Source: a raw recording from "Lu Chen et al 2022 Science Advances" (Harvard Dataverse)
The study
Six head-fixed mice were each imaged in six sessions: air, heat or von Frey filament stimuli to the face, with whiskers intact or trimmed off. Other mice had fibre photometry. The authors' code scores stimuli, whisking and wiping.

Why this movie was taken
It is one recording of this set, not chosen for what it shows, and may be uneventful. Awake C57 mouse c2h4 is on a wheel, whiskers trimmed off. A one-photon miniscope images synapsin-GCaMP6f (brighter with more calcium) in layer 2/3 of barrel cortex, around the C2 barrel. Large left panel: smoothed local dF/F, broad background changes subtracted; black is each pixel's 30th percentile, white +6.7%; vessel outlines there can come from motion or blood volume. Top right: raw fluorescence, same field, half size. Bottom right: mouse camera, log contrast, nearly dark with the lamp off; whisk cycles are not resolved. A halogen lamp heats the whisker pad; lamp on in frames 21-46 (121.6-126.8 s) and 120-146 (141.5-146.7 s). 160 frames, 0.2 s each (mean of 4 at 20 Hz), covering 117.6-149.6 s of 29 min. Brain panels are rigidly motion-corrected. Camera sync is approximate, so sub-second lags are unreliable. Pixel size unknown.

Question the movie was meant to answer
Does calcium activity in this field, or the mouse's visible behaviour, differ between lamp-on and lamp-off periods, and if so, where and when?

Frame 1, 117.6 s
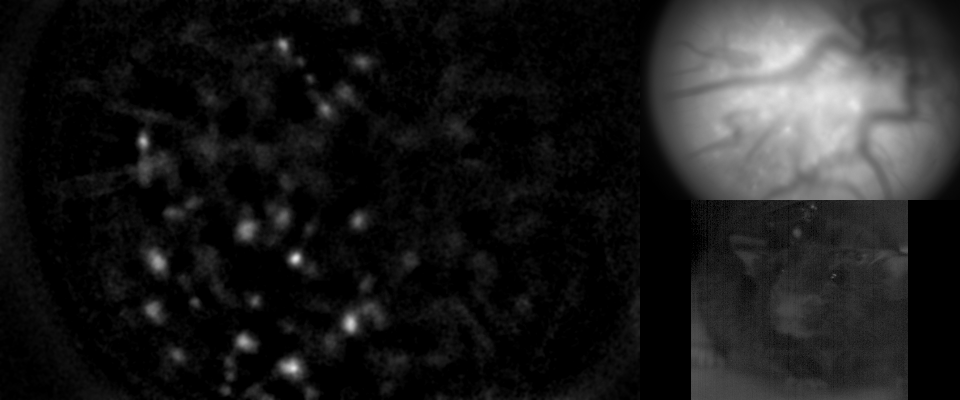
Layer 2/3 neurons of barrel cortex are firing sparsely here, before the lamp comes on. Roughly two dozen compact, probably soma-sized spots stand above their own low-percentile baseline, while most of the field stays near it. Synapsin-GCaMP6f reports calcium entering neurons as they spike, and because it decays over hundreds of milliseconds or longer, some of these cells may have fired shortly before this frame. The active cells flank the long surface vessel that crosses the field; beyond its far branches the cortex is almost silent. Raw fluorescence also falls off there, so illumination, focus or expression could explain the quieter side as well as physiology. Haemoglobin makes the surface vessels dark in raw fluorescence, and the faint streaks among the cells probably follow vessel edges rather than neurites.

Barrel cortex normally receives whisker touch through the trigeminal nuclei and thalamus, and its layer 2/3 cells are known to respond sparsely and to vary with whisking, running and arousal. With the whiskers trimmed, deflection of the shafts is largely removed, though follicles and facial skin remain innervated. Lamp heat should engage thermosensitive and, if hot enough, nociceptive trigeminal endings. The test is whether that input, or the movement it provokes, changes this ongoing activity. The mouse's face and eye are just discernible, with no paw visibly at the face.

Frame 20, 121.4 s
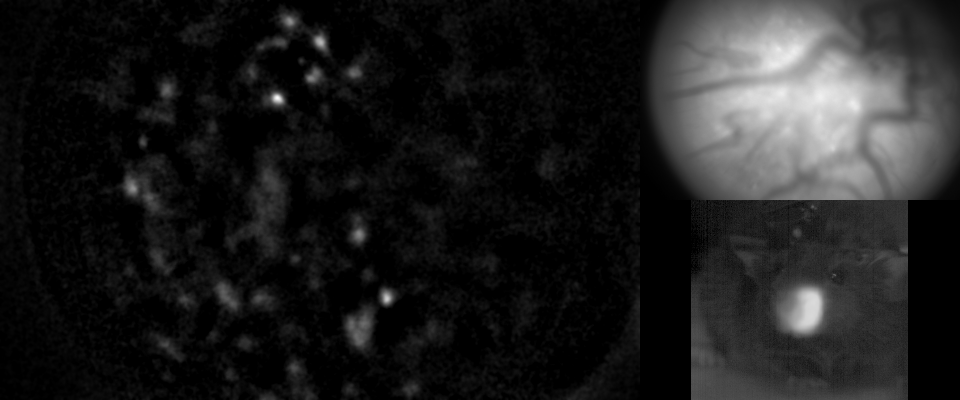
Different layer 2/3 neurons have taken over the sparse firing, and this turnover was under way before the lamp lit. Most cells bright at 117.6 s dimmed over the next one to three seconds, consistent with calcium clearing once spiking slowed. Others rose in their place: a strong, brief elongated signal peaked near 118.8 s, probably a cell partly hidden by a vessel, then a tight group brightened around 120.2–120.8 s, and several cells toward the upper edge of the field were active by the end. A diffuse central patch, present from 118.8 s, may be neuropil or out-of-focus cells, though blood-volume change cannot be excluded.

The lamp now lights the whisker pad, marginally before its listed onset, within the sync uncertainty. No field-wide rise accompanies it, but skin needs time to warm. The earlier turnover therefore sets a variable baseline and cannot be credited to heat. The mouse shows no clear posture change or paw at the face.

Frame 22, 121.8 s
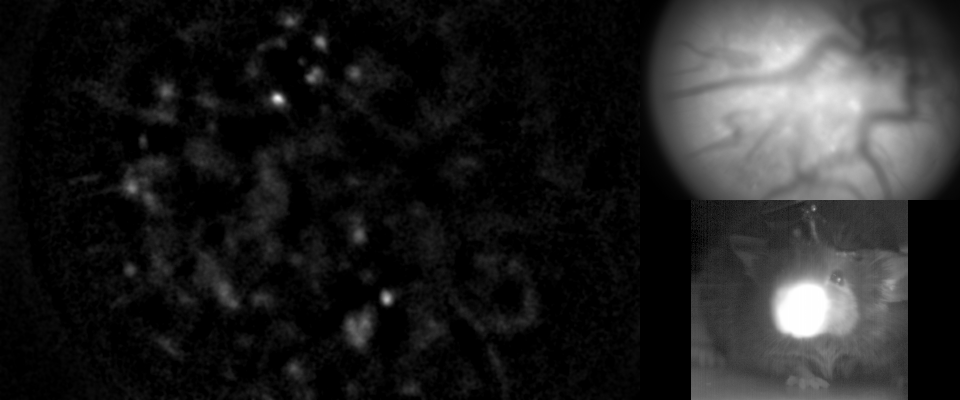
Layer 2/3 activity carries over almost unchanged into the first fraction of a second of lamp light, with no heat-evoked volley visible yet. The same upper-edge cells and the bright pair lower in the field stay above baseline; most hold or dim slightly, as expected if they are mainly clearing calcium from earlier spikes. One small spot appears near the left-hand cells, well within the earlier turnover.

The diffuse central patch weakens, while faint loops and thin lines emerge, including a ring and a curved line on the previously quiet side. Their vessel-like shapes suggest slight brain movement or blood-volume change rather than firing; a small startle or postural shift could cause this, but none is evident.

The halogen filament reaches full glow over about 0.4 s, so facial skin has probably only begun to warm. The mouse keeps its eye open and a forepaw low beneath its chin, not wiping; glare hides the whisker pad.

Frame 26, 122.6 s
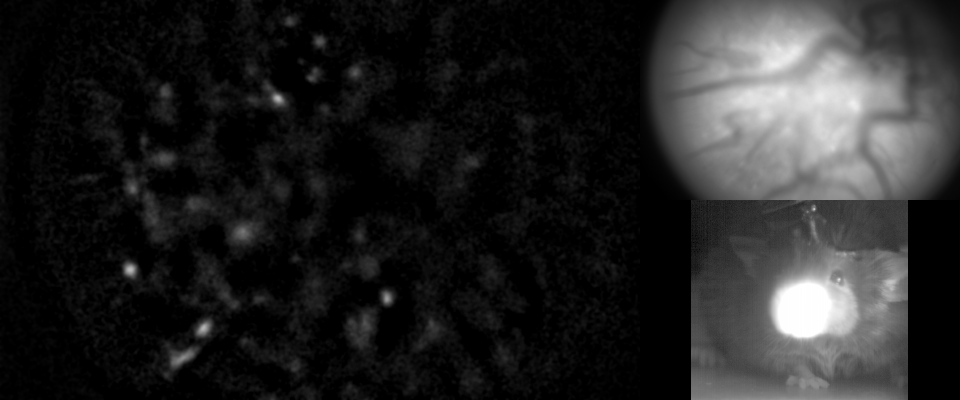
About a second into the lamp light, a few layer 2/3 neurons start firing while others fall quiet, so activity shifts between cells rather than rising across the field. Near the lower-left edge, a round spot and an elongated one beside it emerge by 122.4 s and are clearly brighter at 122.6 s. That quick, local rise fits calcium entering during a short spike burst, probably in neighbouring cells, with the elongated one perhaps partly masked by a vessel. The small left-hand spot noted earlier keeps strengthening, and a broader, blurrier source rises toward the centre, possibly a deeper cell. Meanwhile the upper-edge cells dim, as they would if spiking had slowed.

These recruits could be early heat responders, but similar turnover preceded the lamp. The ring and curved line fade with the lamp still on, favouring transient movement or blood-volume change over sustained heat-driven activity. The mouse shows no withdrawal or wiping; its eye stays open and its paw low.

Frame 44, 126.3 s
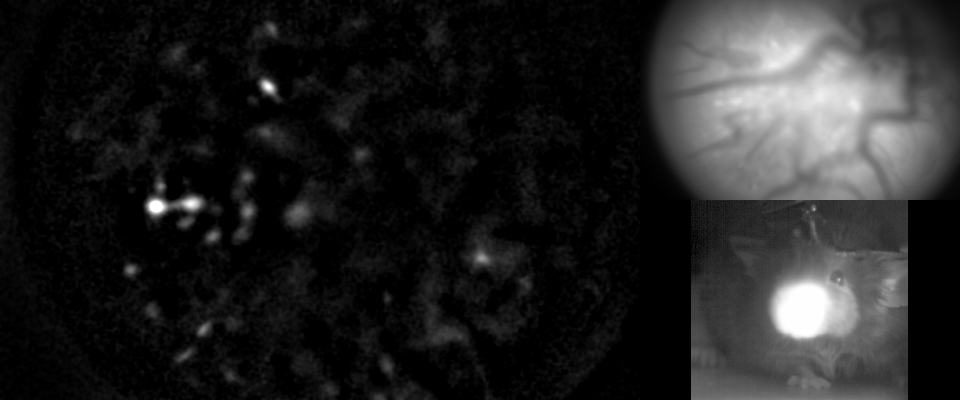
Layer 2/3 activity rises widely about 1.5 s into lamp light, and a left-hand group then keeps firing after the wider rise fades. The area of bright local signal grows about six-fold between 122.4 and 123.2 s, and raw fluorescence of the whole field climbs about 4% by 124.3 s; both fall back largely while the lamp is still on. Part of the step may not be calcium, because vessels darken by about 1.5% relative to neighbouring tissue by 123.4 s, as with dilation, added blood volume or a focus shift. Within it, a patch near the left-hand cells resolves into probable somata: a pair peaks near 124.8 s with a short chain beside it. Brief signals here halve in roughly 1–1.5 s, whereas this pair takes about three, so repeated spiking is likely. A cell toward the upper edge also stays bright, while the lower-left elongated cell peaks near 123.0 s and fades.

The delay fits warming skin driving trigeminal input, but whisking, arousal or spontaneous co-firing could also recruit them; repetition at the next lamp period would help. The mouse makes a slight fur and paw adjustment near 123.4 s, after the rise began, but no wipe or obvious withdrawal.

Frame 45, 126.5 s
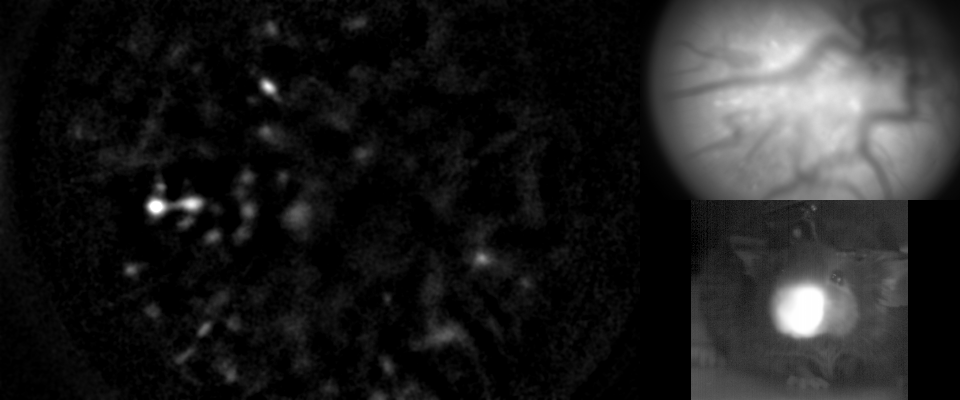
The left-hand layer 2/3 group keeps its calcium raised as the lamp begins to go out, so this first fraction of a second of dimming brings no visible off-response. The bright pair, the chain of cells beside it and the upper-edge cell barely change in 0.2 s. Residual calcium alone could carry GCaMP6f fluorescence across so short a gap, so this does not show that they are still spiking.

The glow on the face shrinks and weakens as the filament cools, slightly ahead of the listed offset, just as it lit slightly early. Skin should stay warm for longer than the light lasts, so trigeminal heat input, if it drives these cells, would probably fade gradually. The coming seconds are the better test. Faint streaks on the quieter side look vessel-like, suggesting slight movement or blood-volume change rather than recruitment. The mouse's eye remains open and its forepaw low, with no wipe.

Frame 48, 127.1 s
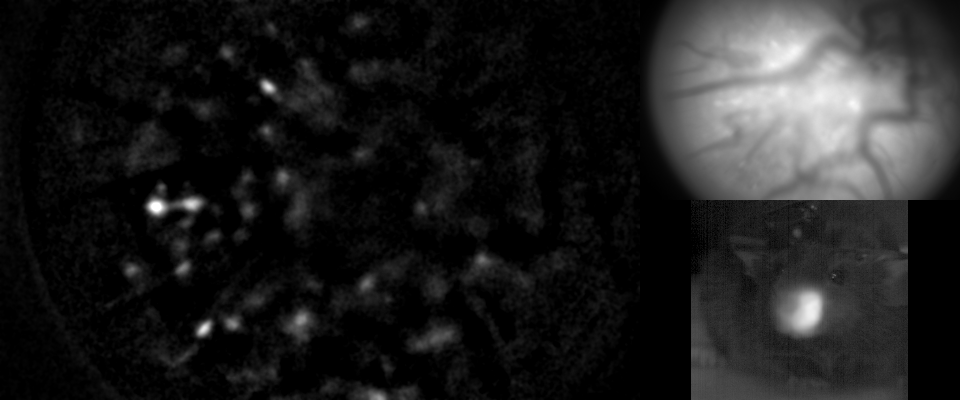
Layer 2/3 activity broadens as the lamp fades: several cells on the lower side of the field brighten almost together by 126.9 s and stay bright at 127.1 s. The clearest is a compact spot in the lower-left group that was active early in the lamp period, probably a cell firing again. Others rise below the left-hand group and in a loose band toward the centre. The left-hand pair and upper-edge cell persist, so the new activity adds to theirs, while the chain beside the pair dims slightly, probably clearing calcium.

Such a synchronous step could reflect a shared input, such as whisking, an arousal shift or the change in light and heat, but none is established. Diffuse patches and vessel-like dark bands strengthen at the same time, so movement or blood-volume change probably contributes, especially to the blurrier spots. The mouse's eye stays open and in place; its paw is now too dim to judge, but no wipe is evident.

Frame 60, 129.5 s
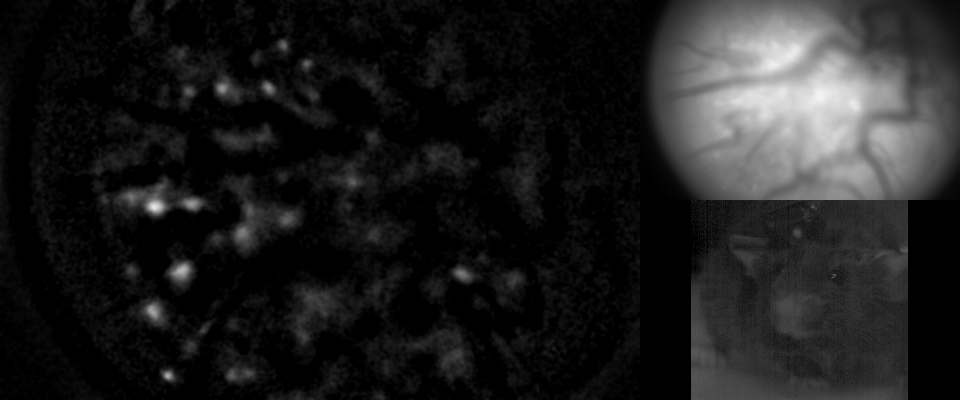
Layer 2/3 activity wanes and turns over after the lamp goes out, then changes abruptly across much of the field at 129.5 s. The lower cells that stepped up at 126.9 s mostly fade by 128.7 s, as expected for calcium clearing after a brief burst. The left-hand pair dims only slowly and is still raised more than two seconds after lamp-off, which suggests continued spiking. Slowly cooling skin could sustain it, but so could ongoing activity unrelated to heat. Meanwhile other cells rise one by one: one below the pair peaks near 128.3 s, one beside the branching vessel is active by 127.9 s, and one at the lower-left edge peaks around 128.7 s.

The mouse makes a small shift of ear, back fur and body outline at about 128.5 s, with no wipe. Raw fluorescence dips at the same time and then starts to recover. From 129.1 s, blurred patches appear together with several spots while the vessels darken relative to the tissue beside them. That is what vessel dilation, added blood volume or a focus shift after a movement would do, so much of this step need not be firing, although two compact left-side spots may include real spiking.

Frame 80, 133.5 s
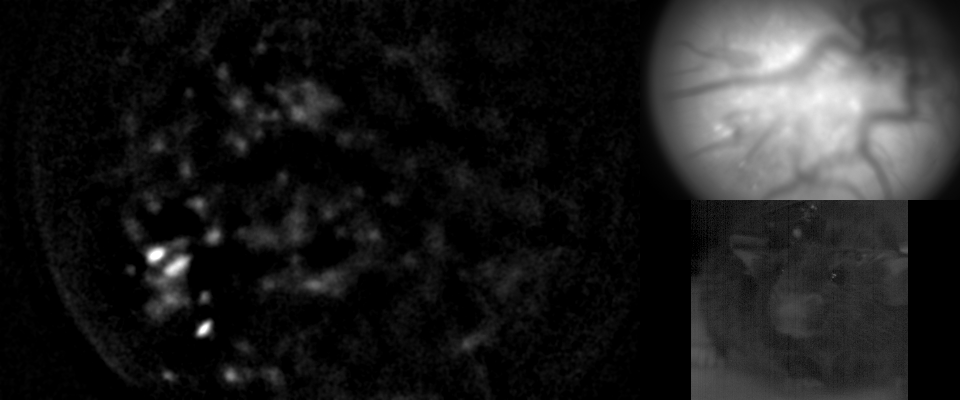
Layer 2/3 produces strong spot-like signals during lamp-off, more than five seconds after the light faded, close in size to those of the heating. The elongated left-side source that peaked near 128.3 s dims by 130.9 s and then flares by 132.1 s, so one cell is probably firing repeatedly. A cell below it peaks around 132.7–132.9 s, and a close neighbour joins by 133.5 s. They brighten raw fluorescence locally by about 7%, compared with about 11% for the strongest cell under the lamp, which favours real calcium entry from spike bursts. Their shared tilt may reflect off-axis optics, so the earlier idea of masking by vessels is less secure.

Before this, the broad vessel-like bands clear by 130.9 s, so that disturbance was transient. Raw fluorescence of the whole field has meanwhile climbed several per cent from its 128.5 s low, without the lamp. An upper cluster of cells is active around 130.9–131.5 s, then weakens, while the left-hand pair fades too. Lingering skin warmth cannot be excluded, but staggered firing this late points towards ongoing activity and weakens the case that strong local activity is heat-specific. The dim mouse view shows no wipe.

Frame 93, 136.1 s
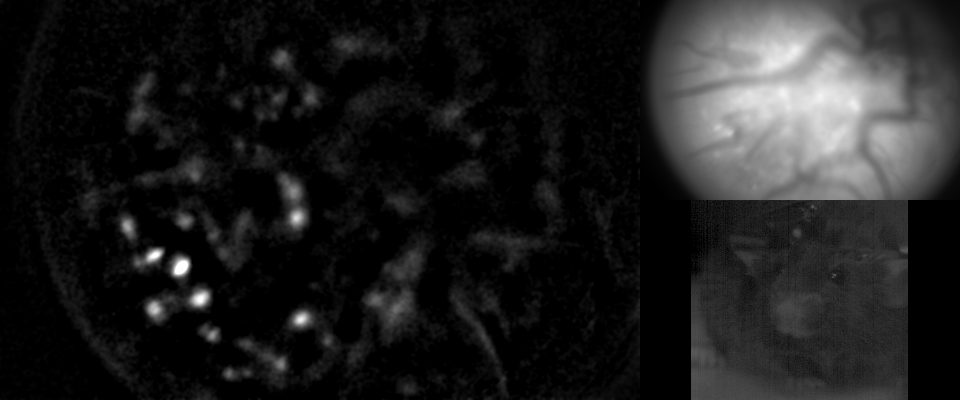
Layer 2/3 firing passes from cell to cell within the left-side group and gains members, although the lamp has been off for more than nine seconds. The close neighbour that joined at 133.5 s is at its brightest around 134 s and then dims. The elongated signal of the cell that flared first gives way by 135.3 s to a compact spot overlapping it but centred slightly to one side, probably an adjacent cell. Below them, a diffuse patch resolves into two spots from 135.7 s, another rises nearer the midline by 136.1 s, and a pair toward the centre emerges from a blurred arc by 135.3 s. Staggered rises over two seconds suggest separate spike bursts, but a slight focus shift could also sharpen blurred patches, and vessel-like lines strengthen on the quieter side.

The newer spots are rounder, so off-axis optics alone explains the earlier tilt poorly. The mouse shows no wipe, and activity this strong without the lamp sets a high bar for the next heat period.

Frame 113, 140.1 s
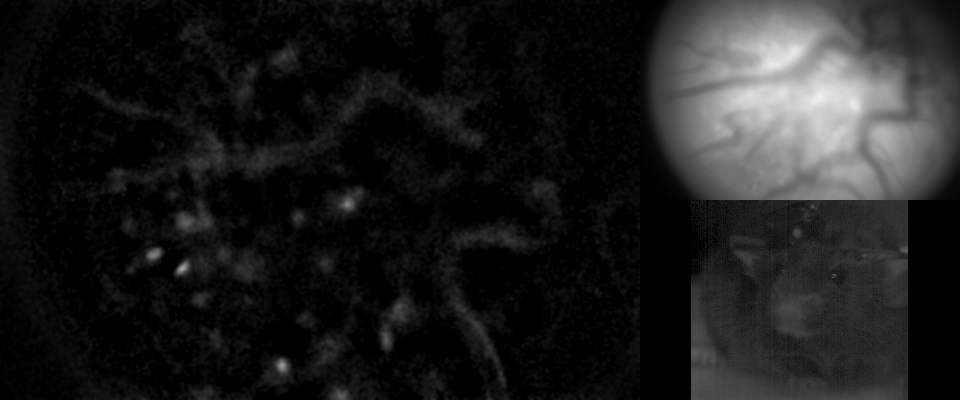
The left-side layer 2/3 group winds down over about four seconds, so its strong lamp-off episode ends before the next heating. Many cells dim together, while the compact cell overlapping the first to flare stays bright longest, until about 138.7 s. That is slow for GCaMP6f clearing a single burst, so spiking probably tapered off. Firing still moves between cells: a close pair above the group strengthens by 136.7 s and lingers, one cell near the lower edge flashes by 139.5 s, and another appears toward the centre by 140.1 s.

By 139.5 s the large branching vessel stands out along its course in the local signal. Its raw fluorescence does not rise: vessel and tissue both dim after 136 s, and the tissue dims more, by about 3.4% against 2.4% by 140.1 s. The outline therefore marks lower contrast between vessel and tissue, from fading diffuse fluorescence, less blood or a focus shift. The blurred patch below the pair is uncertain for the same reason.

The last bright pair look narrow and tilted again as they dim, so their rounder shape at 136.1 s partly reflected brightness and does not argue against off-axis optics. The mouse shows no wipe, and local activity is now at its lowest of the excerpt.

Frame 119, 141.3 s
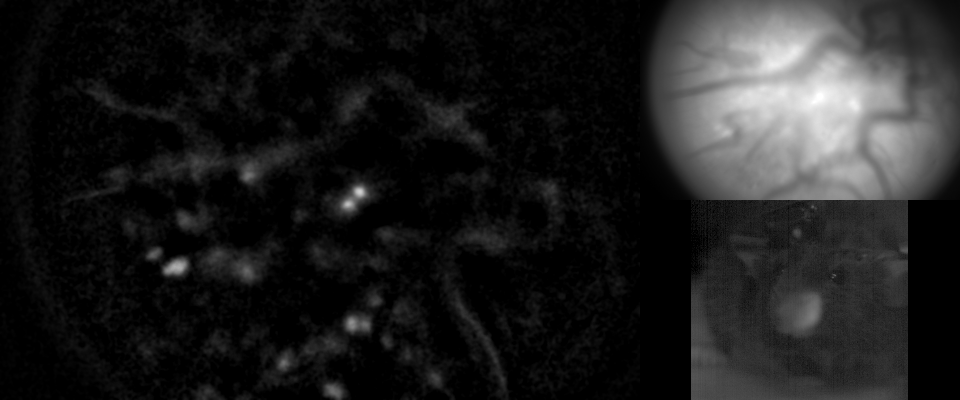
Layer 2/3 firing picks up again about a second before the lamp relights, and the mouse moves at the same time. A close pair of probable somata in the lower group appears by 140.3 s, is bright by 140.5–140.9 s, and dims slightly by 141.3 s. Toward the centre, a second cell rises beside the one already active and becomes the brighter of the two. Among the fading left-side cells, an elongated source emerges at 141.1 s and brightens sharply by 141.3 s. It matches the cell that flared first at 132.1 s in place and shape, so probably the same neuron is firing again.

The mouse's ear, fur, paw and body outline all shift at 140.9–141.1 s, a clear movement in the dark. Raw fluorescence of the whole field rises about 5% from its 140.5 s low as the lamp comes on. The lamp lights only at 141.3 s, again slightly early, so warming cannot have started the cellular rises; arousal or movement may have contributed. The branching vessel dims, then stands out again, and a blurred central band comes and goes, as movement or blood-volume change would produce. No wipe is evident.

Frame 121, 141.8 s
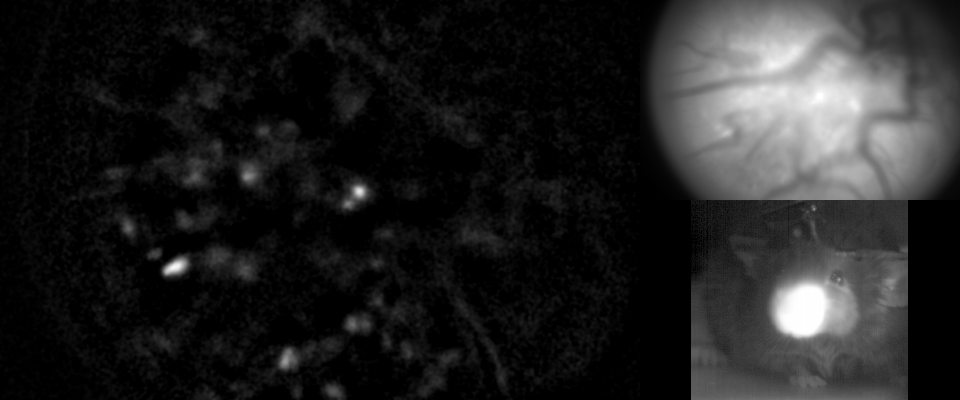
Layer 2/3 firing carries across the second lamp onset much as it did across the first: individual cells rise and fall, with no field-wide volley. The left-side cell that began brightening before the light strengthens further by 141.5 s and holds at 141.8 s, probably through continued spiking. One cell in the lower-left group also brightens, and a small spot appears beyond the left-side cells at 141.5 s and persists. Meanwhile, one member of the central pair and the lower close pair dim, as expected if they are clearing calcium. The lamp nears full glow over about 0.4 s, so the skin has had little time to warm, and these changes fit the ongoing turnover, and perhaps the movement just before light onset, better than heat.

The branching vessel and other vessel-like streaks fade, suggesting that the disturbance around that movement is subsiding. The lit mouse has an open eye, a distinct ear and a low forepaw, with no wipe, so the body shift led to no visible defensive act.

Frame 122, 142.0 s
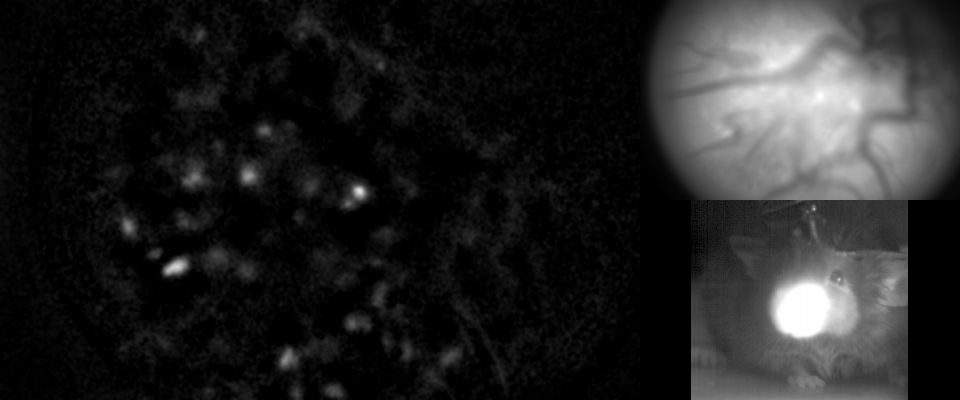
Layer 2/3 cells continue their piecemeal turnover about 0.7 s into the second lamp period, with no heat-evoked volley across the field. The bright left-side cell holds or dims slightly, and the central pair and lower-left cell barely change, so residual calcium could account for much of their signal. A cell near the left edge and one in the left-hand group brighten slightly. A blurred spot also emerges near the lower edge beside the branching vessel. It may be a newly active cell, but one faint rise over 0.2 s beside a vessel could equally be movement or blood-volume change.

The vessel's own outline fades further, so that disturbance is still subsiding. The face is lit more strongly than at 141.8 s, so the lamp was still brightening and the skin has probably only begun to warm. In the first lamp period, the left-hand group rose about 1.5–2 s after light onset, so the comparable window is still ahead. The mouse keeps its eye open and its forepaw low, with no wipe or withdrawal.

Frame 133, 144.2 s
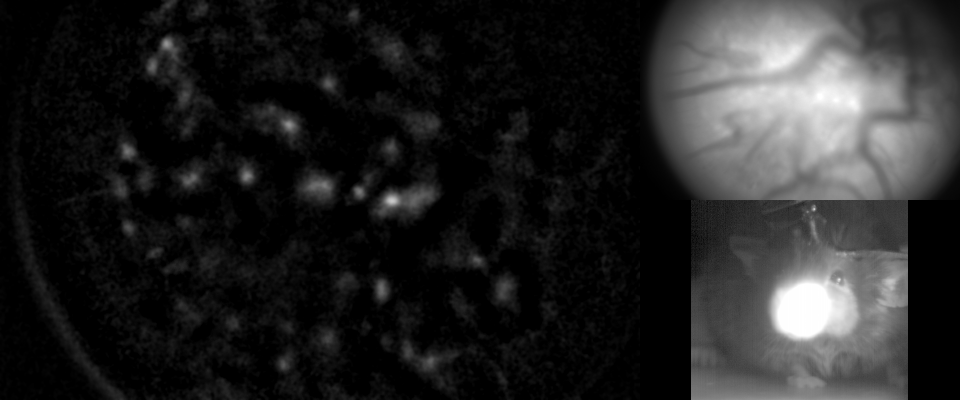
Layer 2/3 activity shifts toward the centre of the field about 2–3 s into the second lamp period, while cells active at light onset quieten. The left-side cell fades first, as expected if calcium is clearing, and bright local signal falls to a low at 143.8 s before rising again. An elongated spot in the lower central field rises by 142.4 s, peaks near 142.8–143.0 s and lingers. Beside the dimming central pair, another probable soma emerges at 143.4 s and is bright by 144.2 s, together with blurred neighbours and an upper-left cluster.

This delay suits skin warming, but the bright left-hand pair of the first heating stays silent. The upper cell of the chain beside it is active in both heatings, yet this time it was already rising before the lamp and peaks by about 142.6 s. The two heatings therefore recruit largely different cells.

The lens rim strengthens as an arc and vessel-like loops appear, suggesting the brain is shifting beneath the lens, so the blurred patches are uncertain. The forepaw's toes blur around 142.6–142.8 s and again near 143.8 s, so the mouse makes small limb movements; movement or arousal could contribute. The eye stays open, with no wipe.

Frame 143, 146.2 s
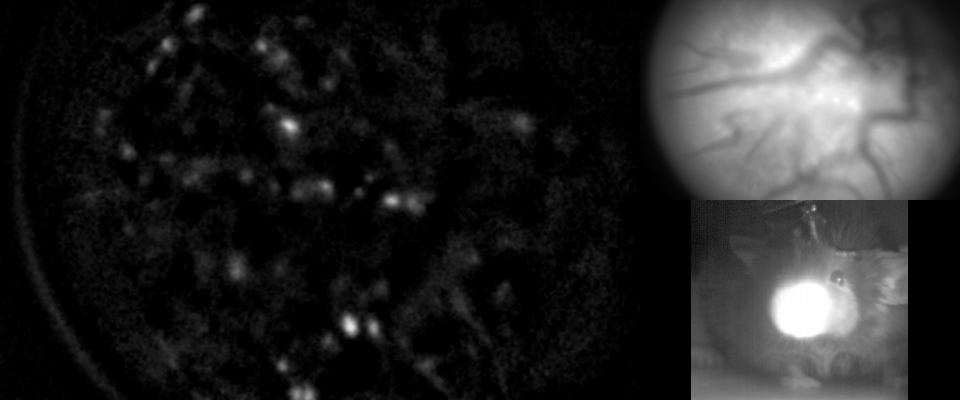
Layer 2/3 activity rises steeply toward 144.8 s and then passes from the central cells to a lower pair late in the second lamp period. The area of bright local signal grows about five-fold between 143.8 and 144.8 s, about 3.5 s after light onset and later than in the first heating. Central cells lead it, then dim gradually with the lamp still on; spiking probably tapers rather than stopping at once. The lower pair is distinct by 145.6 s and strongest at 146.0–146.2 s, and another pair brightens at the lower edge. Their staggered rises could reflect warming skin, but one member of the lower pair also fired just before the lamp relit.

The mouse slides its forepaw sideways along the wheel from 145.4 s, and by 146.2 s the paw has moved part-way back with its toes blurred, though it does not wipe. This is more movement than in the first heating. It could be a response to heat or the start of stepping, and it overlaps the rise of the lower pair, so limb movement or arousal could contribute to that activity. Curved vessel-like streaks strengthen around 144.8–145.8 s, then weaken, so brain displacement or blood-volume change still contributes.

